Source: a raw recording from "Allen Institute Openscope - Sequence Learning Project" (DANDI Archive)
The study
Head-fixed mice passively watch three 2 s greyscale natural movie clips (A, B, C) while two-photon microscopy images four visual cortical areas at two depths each. Random-order sessions come before and after training sessions with the fixed order A-B-C. The study asks whether cortical neurons come to predict a learned sequence, and whether this is common to several areas.

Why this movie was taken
It is one of many recordings in the collection and was not chosen for what it shows. Awake female mouse 688425 (145 days old, Cux2-CreERT2;Camk2a-tTA;Ai93(TITL-GCaMP6f)), no earlier A-B-C training on record, 17 min into the session, repeats 173-183 of 500. Lateromedial visual cortex (LM), 275 µm deep. GCaMP6f in upper-layer excitatory neurons brightens when a cell fires. Left: fluorescence at fixed contrast. Right: same field as dF/F against each pixel's median in this clip, black 0% to white +46%; flickering speckle is noise. 142 frames over 59.32 s, about 0.42 s apart, each averaging 4 raw frames; smoothed and shrunk, 1.21 µm per pixel. Motion-corrected by the authors. Clips run back to back: A starts at 0.7 s, B at 2.7 s, C at 4.7 s, then the cycle repeats about every 6 s. Recorded running speed is 0 throughout.

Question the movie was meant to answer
Which cells, if any, change in brightness during the repeated sequence, when, and is there any relation to the clips?

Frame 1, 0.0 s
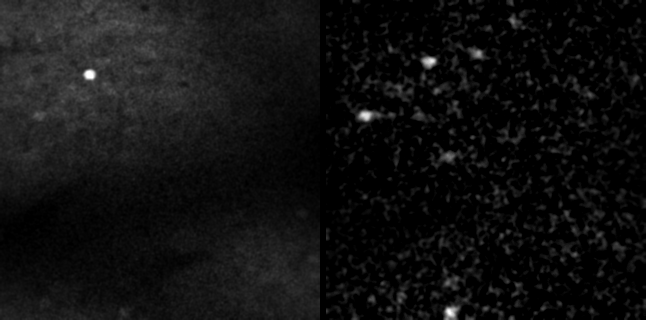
These are upper-layer excitatory neurons of LM, a higher visual area that receives strong input from V1. When such a neuron spikes, calcium enters through voltage-gated channels and binds GCaMP6f, whose fluorescence rises quickly and decays over a few hundred milliseconds, so each brightening reports recent firing, smeared in time. In mouse visual cortex, natural movies typically drive sparse subsets of neurons at particular moments. Here the A-B-C order has already been repeated more than 170 times, so the clip asks whether any cell fires at a consistent phase of the cycle, whether driven by the images or, possibly, by learned expectation.

The frame falls about 1.3 s into clip C, and the population is sparsely active. Three somata stand well above their medians, two in the brighter tissue and one near the opposite edge, with a few fainter cells probably weakly active or decaying. One of the strong cells is also faintly visible in raw fluorescence. The brightest soma there shows no dF/F signal, so it is at its usual level; it may be a cell overloaded with indicator or calcium, not one responding now. The dark band is probably the shadow of an overlying vessel, where activity would be hard to detect. One frame cannot link any cell to C.

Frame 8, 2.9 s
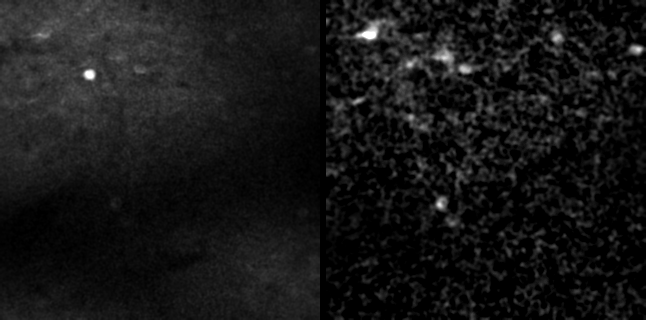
Activity in LM passes from one small set of neurons to another as clip A plays, then becomes broader around the switch to B. The cells active late in C decay within about 0.8 s, as expected for GCaMP6f after firing stops. A soma at the far edge of the brighter tissue brightens around A onset, fades, and brightens again near B onset, so it may respond to clip changes, though one pass cannot show this. Below the shadow, a second neuron fires one strong, brief burst about 0.6 s into A, and a third at the field's border is moderately active just after A onset.

A few other somata flash late in A, at 2.1 s. By 2.9 s, about 0.2 s into B, the strongest soma so far has lit up, while a diffuse rise of about 5% in the brighter tissue suggests many axons and dendrites active together. The field stays in register and the tissue below the shadow does not rise, so movement is an unlikely cause; new images are a likely drive, though arousal could contribute. Two cells were already rising at 2.5 s, before B. One, in the shadowed region, shows nucleus-excluded GCaMP as a ring, so activity is detectable there after all.

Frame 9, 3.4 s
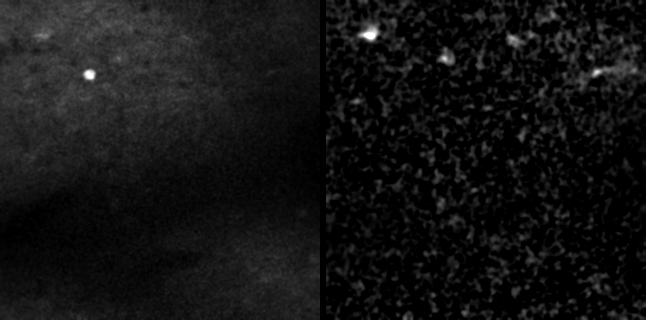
The population response in LM narrows again about 0.7 s into B: most cells active around the clip switch have stopped firing or nearly so, while a few stay active. The diffuse signal in the brighter tissue falls most of the way back within one frame while the field stays in register, which fits a brief volley in axons and dendrites near B onset. The far-edge soma and the ring-shaped cell in the shadow fade too, so their firing was brief.

The strongest soma remains at the dF/F ceiling, so continued firing cannot be told from slow clearance of a large calcium load. Its neighbour in the brighter tissue also persists, now as a partial ring of cytoplasmic GCaMP around a darker nucleus. Meanwhile another soma brightens nearby, and toward the far edge a small elongated structure lights up with a faint extension, probably a dendrite. These later cells may follow image content within B, but only repeats can show that.

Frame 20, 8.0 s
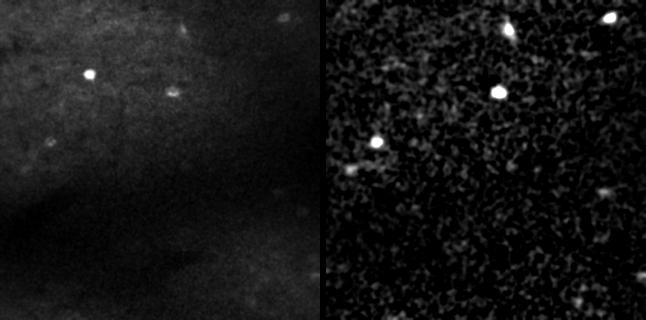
LM stays sparsely active through the rest of B and through C, then recruits a larger, stronger group in the next A, which holds its first repeats. The strongest cell of B fades to a remnant by 4.2 s and is gone by 5.0 s, so its firing had probably stopped soon after 3.4 s. Another soma rises late in B and is brighter 0.3 s into C, so its activity starts before the switch. No broad neuropil rise accompanies C onset, but one of about 3% comes in A at 8.0 s, so such rises are not tied to clip switches.

In A, two somata are already strong at 7.2 s and remain so at 8.0 s, suggesting repeated spiking. A third, its nucleus dark in raw fluorescence, joins by 8.0 s, 1.3 s into A; it also fired at this phase of the previous A. The neuron below the shadow repeats too, about 0.5 s into A in both cycles, and the border neuron is active again near A onset. A tapering soma, probably with the base of a dendrite, fires midway through C and again at 8.0 s, so it is not exclusive to one clip. Other cells vary: one of the two strongest here was almost silent in the previous A, perhaps because of arousal or gaze.

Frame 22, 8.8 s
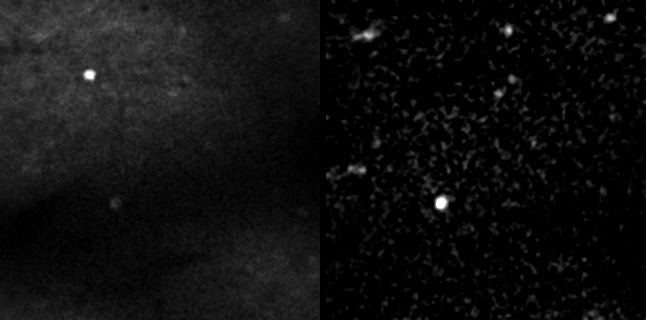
LM hands activity from the mid-A group to a different neuron as A gives way to B at about 8.8 s. Most of the earlier cells have probably stopped firing or slowed. One of the strongest somata drops to a weak signal by 8.4 s, another is only a remnant by 8.8 s, and the tapering soma fades more gradually, consistent with different calcium loads or a few late spikes.

Meanwhile a soma at the edge of the shadow, silent at 8.0 s, rises at 8.4 s and is stronger at 8.8 s. Its firing therefore began about 1.7 s into A, before B appeared. It is the ring-shaped cell, in the same place and at the same phase as in the previous cycle, when it rose at 2.5 s. Another soma along the shadow's upper edge flashes at 8.4 s, as it did more weakly at 2.5 s. Late A thus has its own repeatable responders in both cycles. Late-A images could explain them as well as anticipation of B.

The diffuse rise of 8.0 s is gone by 8.4 s and does not return at the switch, but B has only just begun, too early to exclude another volley.

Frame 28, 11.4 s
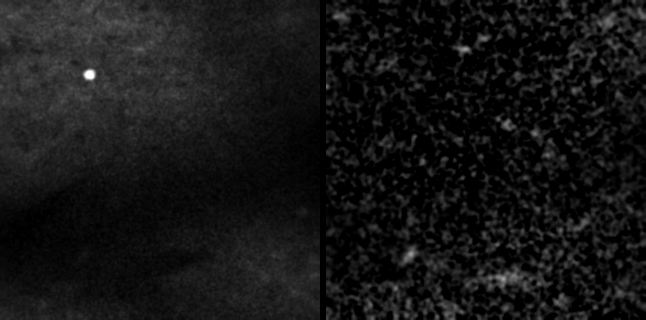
LM shifts its activity between neurons again through B and into C. The ring-shaped cell at the shadow's edge falls steadily from 8.8 s to a trace by 9.7 s, so its firing probably ended near the switch to B. Its neighbour lights up only at 9.3 s, probably a brief burst.

In the brighter tissue, one soma appears at 9.7 s, stays active and peaks at 10.5 s, which suggests repeated spiking rather than one burst. A second soma beside it joins at 10.5 s. Both start before C at 10.8 s and fade within it, so C cannot have triggered them. Late-B images are the simplest drive; anticipation or coincidence remain possible.

No broad volley follows B onset this time, which weakens the idea that the clip switch caused the first one. By 11.4 s somatic activity is weak; one faint soma nearer the shadow is at the same place and phase as a weak response early in the previous C. A diffuse rise of about 3% appears below the shadow and toward the far edge. The field stays in register and sharp, so neuropil activity is likelier than tissue movement.

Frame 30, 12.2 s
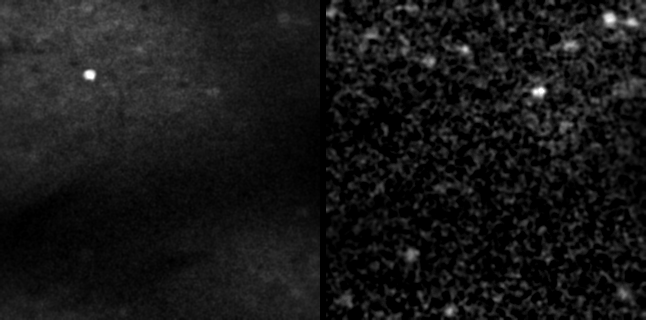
LM recruits a new set of neurons in the second half of C, ending the lull of 11.4 s. The order is staggered. A tapering soma in the brighter tissue, only weakly active at 11.4 s, peaks at 11.8 s and is already fading at 12.2 s, which fits a short burst. It is the cell that joined late in B at 10.5 s, now firing a second time, and not the tapering soma of the previous C and A, which lies more than 50 µm away. A soma at the dim margin beyond that tissue also lights up by 11.8 s but stays strong, and a neighbour joins it. A third soma jumps from near baseline to strong within the last frame, about 1.5 s into C, and is visible in raw fluorescence too.

This spread argues against one shared trigger and fits cells following different moments of the clip. A soma near the opposite border, active at 11.8 s about 1 s into C, is one of the cells that was strong 1.3 s into C at the start, a possible C-locked repeat.

Below the shadow, one soma stays moderately active throughout, while the diffuse patch near it fades. The diffuse signal in the brighter tissue climbs by nearly 3%, probably neuropil activity, since the field stays in register.

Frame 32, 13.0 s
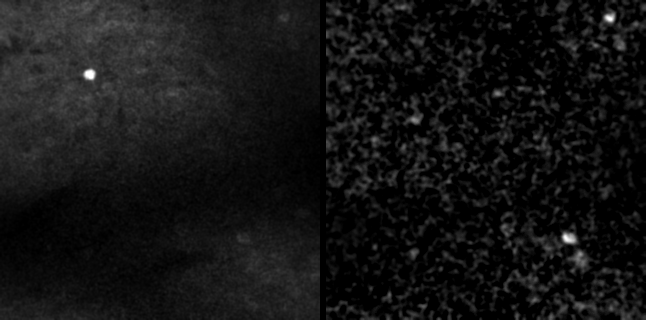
LM's neuropil brightens broadly just before the switch to A at about 12.8 s, while its cells hand over. By 12.6 s most late-C cells have dropped together. The neuron that jumped at 12.2 s leaves only a small remnant at one edge, gone by 13.0 s, so its firing was probably one short burst. At the same moment the diffuse signal in the brighter tissue reaches about 4% above its median, nearly the size of the first volley, and falls by more than half at 13.0 s. The tissue is as sharp and well registered at 12.6 s as before and after, so this looks like many axons and dendrites active together rather than a focus change. It begins in C, so A cannot have triggered it.

The soma at the dim margin weakens at 12.6 s and is strong again 0.3 s into A, which suggests renewed firing.

Below the shadow, a neuron shows nothing at 12.6 s but is strong at 13.0 s, with a ring of cytoplasmic GCaMP in raw fluorescence and a weaker neighbour. It is the cell that fired about 0.5 s into each of the two previous As, so this is its third A in a row. Early-A images are the simplest drive, though this burst comes slightly earlier in the clip and the fixed order leaves anticipation possible.

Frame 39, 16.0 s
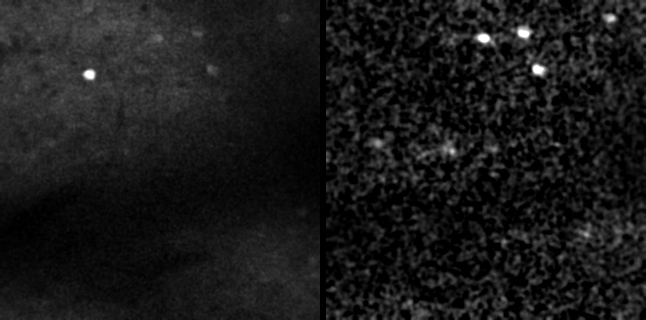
LM passes its activity through several small groups as A plays, then recruits three neurons together in B, two of them for the second B in a row. The cell below the shadow that lit up early in A is gone by 13.9 s, so it fired only briefly. At 14.3 s the soma with the dark nucleus peaks 1.5 s into A, its third A in a row at this phase. The tapering soma brightens too, led by a second soma about 12 µm away that makes the pair look elongated; it also fired in the previous A. The ring-shaped cell is silent at its late-A phase. Just before the switch, another neuron below the shadow fires strongly at 14.7 s and is still decaying 0.3 s into B.

By 16.0 s, 1.2 s into B, three somata near the far edge of the brighter tissue are strong. Two fired at this phase of the previous B, so B's images probably drive them; the third was moderately active during A and is less selective. A diffuse rise of 3-4% on both sides of the shadow accompanies them.

The dim-margin cell stays active through A and B, so neither focus nor one clip explains it well; sustained firing is more likely.

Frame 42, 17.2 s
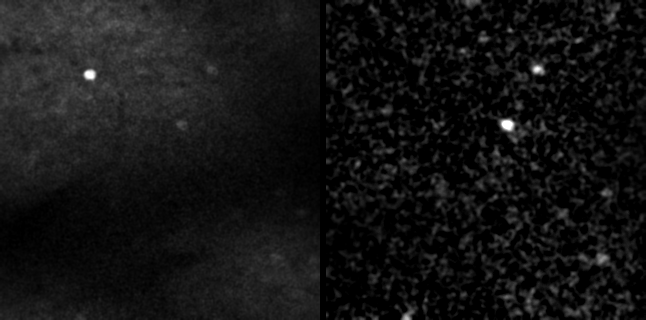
LM lets the late-B trio fall silent at different rates, then one other neuron fires strongly early in C, which began at about 16.8 s. Of the three, one drops to a weak signal by 16.4 s, so its firing had probably stopped by about 16.0 s. The second fades steadily to almost nothing by 17.2 s, while the third is still moderately active then, probably because it fired longer. Different calcium loads could also stagger the decay. The dim-margin cell also drops by 16.4 s, ending its long active period before C.

The new soma, nearer the shadow, shows nothing at 16.8 s and is at the dF/F ceiling by 17.2 s, with a faint ring of cytoplasmic GCaMP in raw fluorescence. The same soma was weakly active 0.3-0.8 s into each of the two previous Cs, so this is its third C in a row at this phase, with a much larger response. That makes a spontaneous burst unlikely and points to C's first images, although the fixed order leaves anticipation possible. The strength of the response varies far more than its timing. No broad neuropil volley accompanies this switch.

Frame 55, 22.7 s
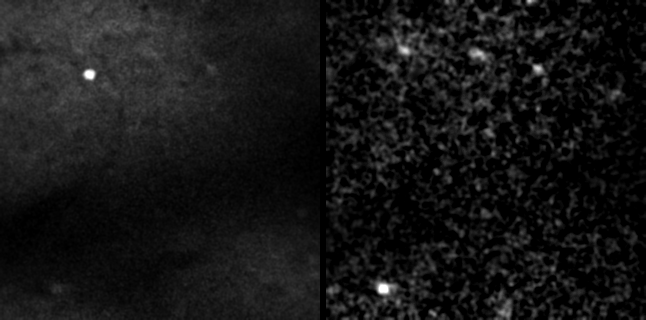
LM keeps passing activity between small groups through C and A, falls almost silent early in B, then recruits several neurons by the switch to C at about 22.8 s. The strong early-C cell is gone by 18.1 s, so its burst was brief, and other somata fire later in C; one of them was also strong 1.3 s into C at the start.

Just into A, at 18.9 s, two cells in and below the shadow are moderately active. The early-A neuron below the shadow is barely above baseline, so its run weakens here. From 19.8 to 20.2 s the tapering soma and its close neighbour fire together, their third A in a row at a similar phase, while the soma with the dark nucleus stays near baseline. The small soma at the shadow's upper edge flashes again at 20.6 s, near the end of A.

Midway through B, at 21.9-22.3 s, one of the two B-repeating cells fires for the third B in a row, about 1 s into the clip; its partner does not. At 22.7 s a cell below the shadow is strongest, and the diffuse signal in the brighter tissue rises by about 4%. The far-edge cell seen at 17.2 s is active again, for the third time around the B-to-C switch. C has barely begun, so late-B images, anticipation or spontaneous firing are likelier drives than C's images.

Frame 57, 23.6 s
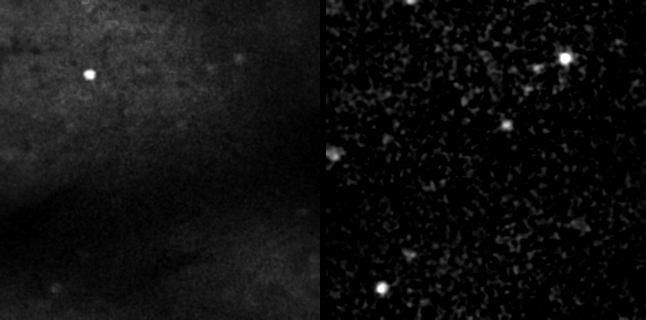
LM hands its activity to new neurons within the first second of C, which began at about 22.8 s. A soma in the brighter tissue nearer the shadow, near baseline at 22.7 s, is strong by 23.1 s and already fading at 23.6 s, as expected for a brief burst. It is the early-C cell again, in the same place and at the same phase, its fourth C in a row; this supports a response to C's first images. A far-edge cell active before the switch peaks at 23.1 s and then drops to a weak signal. A soma at the dim margin becomes strong only at 23.6 s, so these cells are recruited in turn.

The neuron below the shadow weakens at 23.1 s and is strong again at 23.6 s. The tissue does not lose focus at 23.1 s, so two bursts are the likelier explanation. The diffuse signal seen at 22.7 s falls, so no sustained neuropil volley follows C onset.

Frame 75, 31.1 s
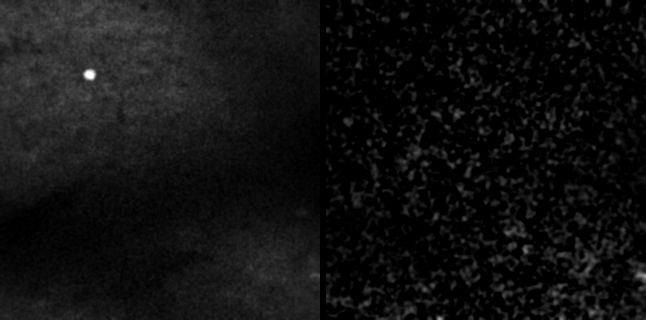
LM stays sparsely active for another full cycle, with several neurons firing at the phase they used before. The late-C neurons of 23.6 s are silent by 24.8 s, just into A. The border neuron below the shadow lights up at 24.4 s and is strong 0.9 s into A, and at 25.2 s the early-A neuron below the shadow fires at its usual phase, its fourth strong A of five. About 1.3 s into A, at 26.1 s, a soma lights up in the brighter tissue. It is not the tapering soma, which lies about 75 µm away and stays silent in this A, but the neuron that dominated A at 7.2-8.4 s. The small soma at the shadow's upper edge then flashes at 26.5 s, as late in three earlier As.

Early B is nearly quiet, as in the previous cycle. Another soma fires late in B, and the early-C cell responds weakly at 29.0-29.4 s, its fifth C in a row. At 29.9 s one central neuron fires strongly beside two weaker ones. The border neuron fires through most of C this time and is weakening at 31.1 s, 0.3 s into A, so its timing is broad. A faint diffuse rise lies below the shadow, where the early-A neuron is silent at this moment.

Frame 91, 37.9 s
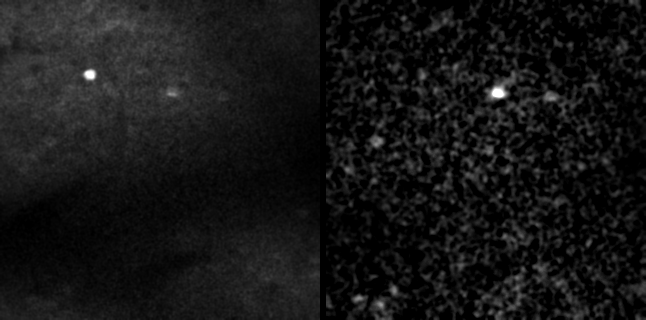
LM passes activity through different groups from A into B, nearly falls silent late in B, then fires strongly in C and again in the next A. At 32.4 s, 1.6 s into A, several scattered somata are moderately active, including the small soma at the shadow's upper edge, in its fifth A of six at this phase. The tapering soma is silent, so its run has ended.

Different cells are active 0.4 s into B, so the quiet early B of the last two cycles is not a rule. One, at the dim margin, is silent at 34.5 s and active again midway through C.

At 35.3 s, 0.5 s into C, the early-C cell fires strongly for the sixth C in a row, the most regular clip-locked response so far, and is almost gone by 35.8 s. By then another neuron near the border is at the dF/F ceiling beside an elongated neighbour; both persist to 36.6 s, suggesting repeated spiking. The central cell strong at this phase of the previous C is silent. In A, the neuron of 7.2-8.4 s and 26.1 s is strong again from 37.4 s and still so at 37.9 s, 1.1 s into the clip, with a faint process. The weak diffuse rise on both sides of the shadow is probably neuropil activity.

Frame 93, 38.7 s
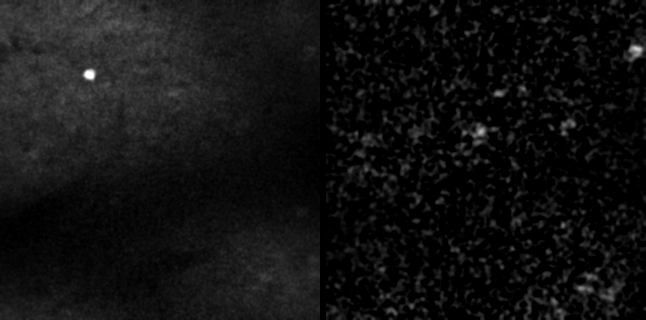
LM ends its late-A activity and passes firing to a weaker, scattered group just as B is due at about 38.8 s. The strongest neuron stays near the dF/F ceiling at 38.3 s, 1.5 s into A, then falls to a trace by 38.7 s. Its firing had therefore probably stopped near 38.3 s, although the ceiling hides when decay began. Its position shows it to be the neuron strong in mid-A at 7.2-8.4 s and again at 26.1 s, so it prefers this part of A without firing in every cycle.

A neighbour in the brighter tissue and a neuron below the shadow peak at 38.3 s and largely vanish within one frame, which fits brief bursts ending before B. The one below the shadow also fired at this phase of the previous A, at 32.4 s.

By 38.7 s the far-edge soma of the opening cycle is the strongest, with a moderate central cell and weaker ones. B has had no time to act, so late-A images, anticipation or spontaneous firing are likelier drives. The diffuse signal falls, giving no sign yet of a B-onset volley.

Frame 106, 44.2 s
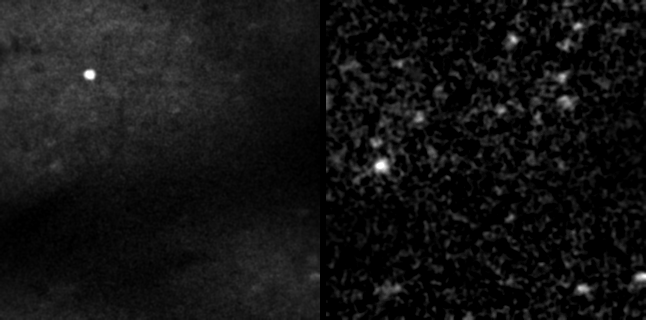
LM goes nearly quiet through B and early C, fires a group of four or five neurons in mid-C, then recruits its widest group since 12.2 s late in A. The neuron leading at the B switch is silent 0.8 s later, when a compact soma fires alone. A different dim-margin neuron follows late in B and weakens in C, and there is no sign of a B-onset volley. The early-C cell fails for the first time in seven Cs. At 41.7-42.1 s, about 1 s into C, several somata fire together, including the one near the opposite border that was active at this phase at 0.0 and 11.8 s.

By 42.5 s, late in C, the border neuron below the shadow is at the dF/F ceiling and visible in raw fluorescence. It stays there 1 s into A and is weaker by 44.2 s, as around most earlier C-to-A switches but longer.

At 44.2 s, 1.4 s into A, about ten scattered cells are active. The strongest, near the shadow, is not the ring-shaped late-A cell, which lies more than 80 µm away, but one that also fired 1.4 s into the first A. The dark-nucleus soma, the neighbour of the tapering soma and the neuron of 38.3 s below the shadow are active again as well. Late A therefore recruits a recurring set, in changing combinations.

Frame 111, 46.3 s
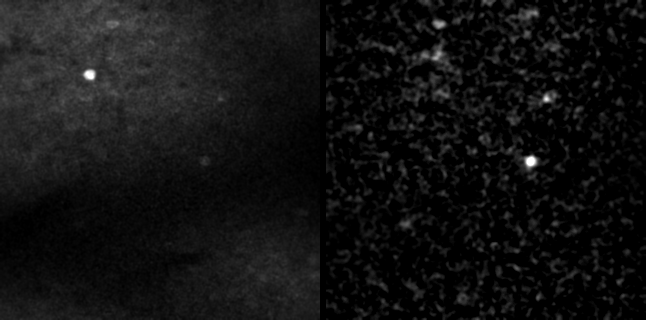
LM's broad late-A activity collapses just before B, due at about 44.8 s, and B then recruits a new, smaller group. By 44.6 s, the strong neuron near the shadow leaves only a weak remnant and most others are near baseline. Such a joint fall fits a shared, brief drive that has ended; the diffuse signal falls too, by about 3%, while the field stays in register, so neuropil activity probably ended with it.

Early B is quiet again, with two weak cells and no onset volley, until a neuron at the field's border fires strongly but briefly at 45.4 s. The B cell near the far edge that fired at 9.7, 16.0 and 21.9 s joins at 45.4-45.9 s, again about 1 s into the clip. A central neuron near the shadow is weakly active at 45.4 s, fades to a speck, and reaches the dF/F ceiling at 46.3 s, 1.5 s into B. Its ring of cytoplasmic GCaMP in raw fluorescence confirms a soma, and the renewed rise suggests a stronger second burst.

Two other somata join it, with diffuse signal in the brighter tissue. Mid-to-late B has recruited groups in several earlier cycles, mostly of changing cells. B's images or anticipation of C could drive this.

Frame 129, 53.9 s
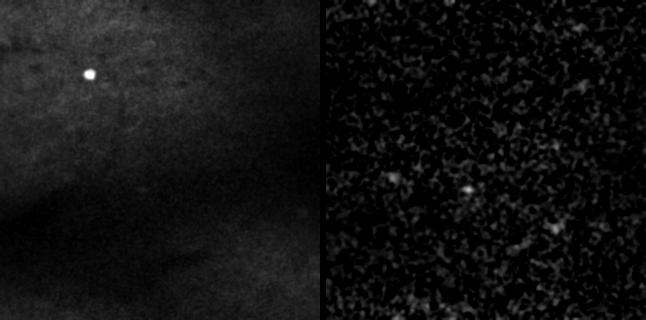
LM fires a strong group in mid-C and then recruits one neuron again at the same phase of B. At 47.5-48.0 s, about 1 s into C, at least five somata of the brighter tissue fire together, with a diffuse rise of about 2%. Three of them fired at this phase of C before, at 11.8, 29.9 and 41.7-42.1 s, so they follow the clip but skip most cycles. The early-C cell is silent in both Cs here, as in the one before, so its run of six Cs has ended. The next mid-C holds only a few weak cells.

The border neuron below the shadow rises at 48.4 s, just before A begins at about 48.8 s, stays at the dF/F ceiling and is weaker 1.3 s into A, much as in the previous cycle; it has been active around most C-to-A switches. Late A is weaker than last time, with mostly diffuse signal, and early B is again nearly silent.

The central cell near the shadow that was strong at 46.3 s stops by 47.5 s and is strong again by 52.2 s, 1.4 s into B, at the same place and with cytoplasmic GCaMP faintly visible in raw fluorescence. A second neuron with a visible process fires beside it. Late-B images are the simplest drive; with two cycles, anticipation of C or coincidence remains possible.

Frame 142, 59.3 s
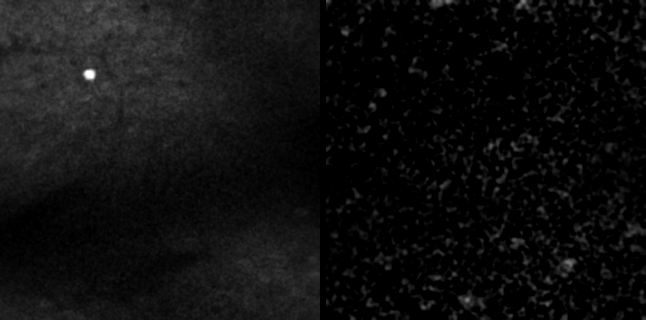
LM keeps its sparse firing to the end, and several neurons return at their usual phase. The field-border neuron below the shadow is quiet at 53.9 s, reaches the dF/F ceiling as A begins at about 54.8 s, persists 0.7 s later and is weaker at 56.4 s. It has now been active around eight of ten C-to-A switches, most strongly in the last three; late-C images, A's onset or anticipation could drive it. The early-A neuron below the shadow fires 0.3 s into A, at its old phase after several silent cycles, and the neighbour of the tapering soma is moderately active in A again.

The late-B candidate weakens: the central cell near the shadow is not evident at 58.5 s, 1.7 s into B, so its two matching bursts were coincidence or an unreliable response. Late A again lacks a broad group. In B, a far-edge soma fires at 57.6-58.1 s and the recurring B cell rises with it at 58.1 s. A compact cell below the shadow and border neurons, one with a visible process, fire late in B; one of them also fired across the previous B-to-C switch. Nearly all have faded by 59.3 s, early in C.

Many cells thus keep a preferred moment but skip cycles and vary in strength, and fixed-order repeats alone cannot separate image drive from prediction.

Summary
LM's upper-layer excitatory neurons encode natural movies sparsely: a spike burst admits calcium, GCaMP6f brightens, and the signal decays over hundreds of milliseconds. Over about ten A-B-C cycles, activity passed between small groups, with many bursts gone within a second. Many cells nevertheless came back at their own moment of the sequence. In V1, too, neurons respond to movies in sparse, well-timed but stochastic episodes (PMC8397750). Diffuse rises of 3-5% in the brighter tissue, probably neuropil, came at 2.9, 8.0, 12.6, 16.0 and 22.7 s, at different phases, so no one clip switch caused them; the field stayed in register and in focus. About 1-1.5 s into A and into C, more cells were active (about four at a time) than in the first half second of any clip (about two). The widest groups came in late A (8.0 and 44.2 s) and late C (12.2 s). By 59.3 s, early in C, only weak remnants remained. Running speed stayed at zero, but gaze and arousal were unmeasured here.

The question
Yes: many neurons change in brightness, and a large minority do so in relation to the clips. Of 71 active spots, 27 were locked to the 6 s cycle, against at most one when other periods were tried. The clearest were a soma near the shadow that fired 0.3-0.8 s into six successive Cs (5.0 to 35.3 s, strongest at 17.2, 23.1 and 35.3 s) and then fell silent; a neuron below the shadow early in A (1.3, 7.2, 13.0, 25.2 and 55.1 s); a soma late in A (2.1, 8.0, 14.3, 38 and 44.2 s); one about 1 s into B (9.7, 16.0, 21.9, 45.9 and 58.1 s); and a border neuron active around eight of ten C-to-A switches. None responded in every cycle. The central late-B cell matched only at 46.3 and 52.2 s. A fixed order cannot separate image drive from anticipation. In a random-order recording of the same field four days later, however, the early-C soma responded in six of eight Cs, whatever came before, and in no A, B or grey period. C's images therefore probably drive it.

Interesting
1. The brightest soma stays filled and steady throughout, within a few percent. In the random-order recording a bright soma at the matching place fired for many seconds and its dendrites lit up, so it is probably a living neuron that was silent here. Confidence is moderate. It may carry excess indicator or be driven by running, since the mouse ran in that session. Tracking it across all sessions with running speed would test this.

2. Each clip begins quietly, not only B, and activity builds over the first second of A and C. The sharp fall from late A to early B at 44.2-44.6 s came before B. Visual latency, adaptation to each clip's opening or image content could explain it. Confidence is low to moderate. Averaging all 500 repeats and comparing with random-order sessions would tell whether it belongs to clip position or content.

3. Clip-locked cells change over tens of seconds: the early-C soma stops after six Cs, while the border neuron's response becomes longer in the last three cycles. This could reflect gaze, arousal, gain changes, learning or chance. Confidence in the change is moderate, in any cause low. Tracking these cells over the session with pupil and eye position would distinguish these.

